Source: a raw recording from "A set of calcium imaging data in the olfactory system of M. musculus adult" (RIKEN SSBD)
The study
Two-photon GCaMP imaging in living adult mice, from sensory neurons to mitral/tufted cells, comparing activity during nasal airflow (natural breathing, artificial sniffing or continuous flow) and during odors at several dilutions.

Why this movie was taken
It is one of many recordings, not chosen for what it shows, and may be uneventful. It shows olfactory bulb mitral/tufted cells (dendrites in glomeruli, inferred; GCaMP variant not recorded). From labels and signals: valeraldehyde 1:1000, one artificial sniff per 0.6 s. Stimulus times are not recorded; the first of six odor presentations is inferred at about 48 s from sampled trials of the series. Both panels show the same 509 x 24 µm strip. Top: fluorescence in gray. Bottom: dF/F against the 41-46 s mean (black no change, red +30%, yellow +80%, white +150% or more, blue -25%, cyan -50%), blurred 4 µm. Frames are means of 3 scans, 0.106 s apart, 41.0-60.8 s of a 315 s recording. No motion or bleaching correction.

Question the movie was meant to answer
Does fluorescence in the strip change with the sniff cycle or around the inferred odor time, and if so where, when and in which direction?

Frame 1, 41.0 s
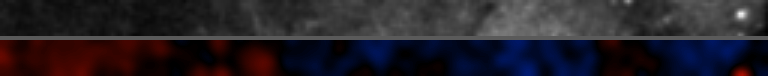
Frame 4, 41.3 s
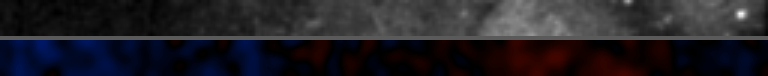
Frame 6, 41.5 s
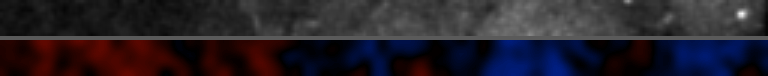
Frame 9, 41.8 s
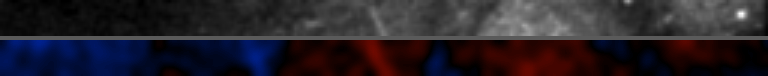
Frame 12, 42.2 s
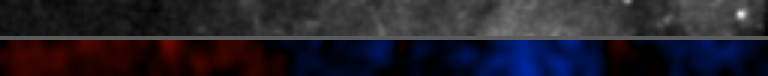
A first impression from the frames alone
Odor regroups the glomeruli: the tuft swings with the bright patch under airflow but with the dim neuropil, against the patch, during odor. Seen: before odor the middle region that becomes the recruited tuft tends to share the sign of the bright patch and oppose the dim neuropil. Both are low at 41.0 and 42.2 s, and both are up at 41.8 and 43.8 s, with the oblique process in the tuft brightening. The same pairing returns at 55.9, 57.3 and 60.2 s. During the odor response the pairing changes: tuft and dim neuropil are high together at 49.5 and 50.0 s while the patch is near baseline, and the patch is high at 50.2-50.6 s as both fall. The notes treat each alternation separately and do not report this change of partners. Inference: the phase of airflow drive does not set the order of odor drive. Possible reasons are different latencies of odor and mechanical responses, or inhibition of the patch recruited only when the tuft is strongly driven. Weakness: the tuft's resting swings are small, could include focus movement, and only one odor response is seen.

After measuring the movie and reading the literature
Odor re-times a glomerulus that followed airflow
In one recording of a mouse smell center, a region that weakly followed its bright neighbor in 10 of 12 stretches of plain air pulses instead rose with a different region, opposite that neighbor, in the one odor response filmed, and much the same odor order appeared in the one recording with steady air.

Untested first: only one of six odor presentations is in the file, there is no calcium-insensitive channel, and no stimulus or airflow trace. The timing is measured; its cause is not.

A first reader saw, in stills, that the region most recruited by odor (the tuft) seemed to swing with the bright patch under plain air pulses but with the dim region during odor. Using every frame, this holds for this strip and this one response.

At rest all regions follow the 0.6 s pulses. The tuft's swing is about 4%, above noise and repeatable before and after the odor. It trails the patch by 36-39 degrees and is 127-139 degrees from the dim region. It is nearer the patch in 10 of 12 independent two-cycle windows and 17 of 24 single cycles, so the partnership is loose. Nine of nine sub-regions agree in sign, though two lag the patch by 71-80 degrees.

During the two odor pulses the tuft is 15 degrees from dim and 180 degrees from patch; 0 of 12 independent resting windows match. Taken singly, the pulses put it 145-152 degrees from the patch. Subtracting the resting rhythm leaves the change. The patch keeps its airflow timing, dim advances about 0.1 s, and the tuft moves most. Dim and patch stay opposed throughout, so one region changes partner; the glomeruli do not regroup in general.

Frame averaging, smoothing and lateral motion do not produce this. Focus movement and mixed neuropil are not excluded for the small resting swing: the tuft's process exceeds its flanks only slightly.

The continuous-airflow movie has no consistent rhythm before odor, yet shows a similar odor order: dim and tuft near 49.2-49.3 and 49.9 s, patch at 49.56 s and later. There the patch is delayed (-116 degrees from tuft), not in exact antiphase. In 1 of 1 movie, then, the odor order did not need an airflow rhythm, which supports the reader's main inference. Inhibition of the patch is unsettled: its dip is unusual under continuous flow (0 of 72 earlier windows lower) but ordinary under pulses (17% lower).

The nearest paper I opened, PMC8059884, shows that glomeruli have diverse, odor-dependent timing and finds little sign of lateral suppression. The likely source, Iwata and colleagues 2017, is cited for glomerulus-specific airflow oscillations underlying phase coding of odor; I could not read it, and it probably contains the general result. What remains is one clear example of odor overriding a weak airflow-set timing relation, with a useful comparison movie.

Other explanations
1. Patch inhibited when the tuft is driven. For: in continuous flow the patch falls to a mean of -0.126 over frames 77-79, lower than 0 of 72 pre-odor windows of the same length. Against: in the periodic movie its mean of -0.073 over those frames is undercut by 17% of pre-odor windows (4% for frames 77-80), and no single frame goes below its earlier minimum of -0.173. A slow odor response fits too. One presentation each; about 0.35 as a contributor, untested.

2. Tuft resting swing is motion or focus. Against: lateral movement at the rhythm is below 0.1 enlarged px and similar in both movies; the dot at x=627 shows no reliable modulation (0.0049 / 0.0024 against 0.0053 / 0.0047). Not decisive: the dot at x=663 and the bright spot are modulated, with their glomerulus's phase, and axial motion was not measured. About 0.1.

3. Tuft resting swing is light or neuropil from elsewhere. Against: amplitude falls to 0.001-0.003 about 30 um beyond the patch's other edge; the process is modulated beyond its flanks, but only just (0.0056 against 0.0048 before; 0.0049 against 0.0036 after). The uneven phase within the tuft suggests that mixed sources are possible. About 0.2 as a substantial contributor.

4. Display, saturation or chance. About 0.03 for the main-movie comparison; gray values were used throughout.

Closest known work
Nearest opened: PMC8059884 (passages). Same: glomeruli have diverse inhalation-linked timing that differs by odorant, with excitation and suppression. Differs: glutamate imaging, and the passages read do not compare two glomeruli's relative phase under clean airflow and odor. It reports little evidence for lateral suppression of mitral/tufted cells, which weakens rival 1.

PMC6597857 (opened, passages): artificial inhalation, diverse odor latencies; clean-air responses too rare to compare latency. PMC7378796 (opened, passages): sniff-locked calcium and phase preference; no pairwise odor comparison in passages read. PMC12506969 (opened, passages): airflow discrimination; cites Iwata. PMC13116878 (opened, passages): basal map depends on airflow. PMC6325545 (opened, passages) and PMC7485133 (opened, no match): no matching result. PMC3027679 (not opened; abstract opening): flow rate reshapes rat odor responses.

Iwata et al. 2017: not opened; probably contains the general result. Left as possibly new: only the description of this pair of regions, with the continuous-flow comparison.

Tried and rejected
Against the reading: 2 of 12 and 7 of 24 resting windows do not favor the patch; sub-regions at x 420-460 lag it by 71-80 deg; single odor pulses are 145-152 deg from patch, not 180; continuous flow gives -116 deg, and 1 of 12 of its windows passes the odor threshold by chance; process-minus-flank modulation barely exceeds noise. In the continuous movie after odor, the tuft has a weak 1.67 Hz component (0.0045 against 0.0036) with poor phase consistency, 0.43.

Rejected: repeated frames; lateral motion; addition of the resting rhythm as the sole cause; a swap by the dim region, which stays opposed to the patch.

Processing: frames average 3 scans at 0.106 s, about 5.7 samples per cycle, so lags below about 0.05 s are uncertain, but averaging treats all regions alike and cannot turn same-phase into antiphase. The excerpt holds 1 of 6 presentations. Light smoothing and region averaging blur small structures; 9 of 9 tuft sub-regions agree. Gamma was inverted; the unknown black level affects percentages, not phase. The stills shown to the first reader were a subset; all 188 frames were used here.

Not run: six presentations, calcium-insensitive channel, axial motion. PMC6596515 unreadable; searches exhausted.

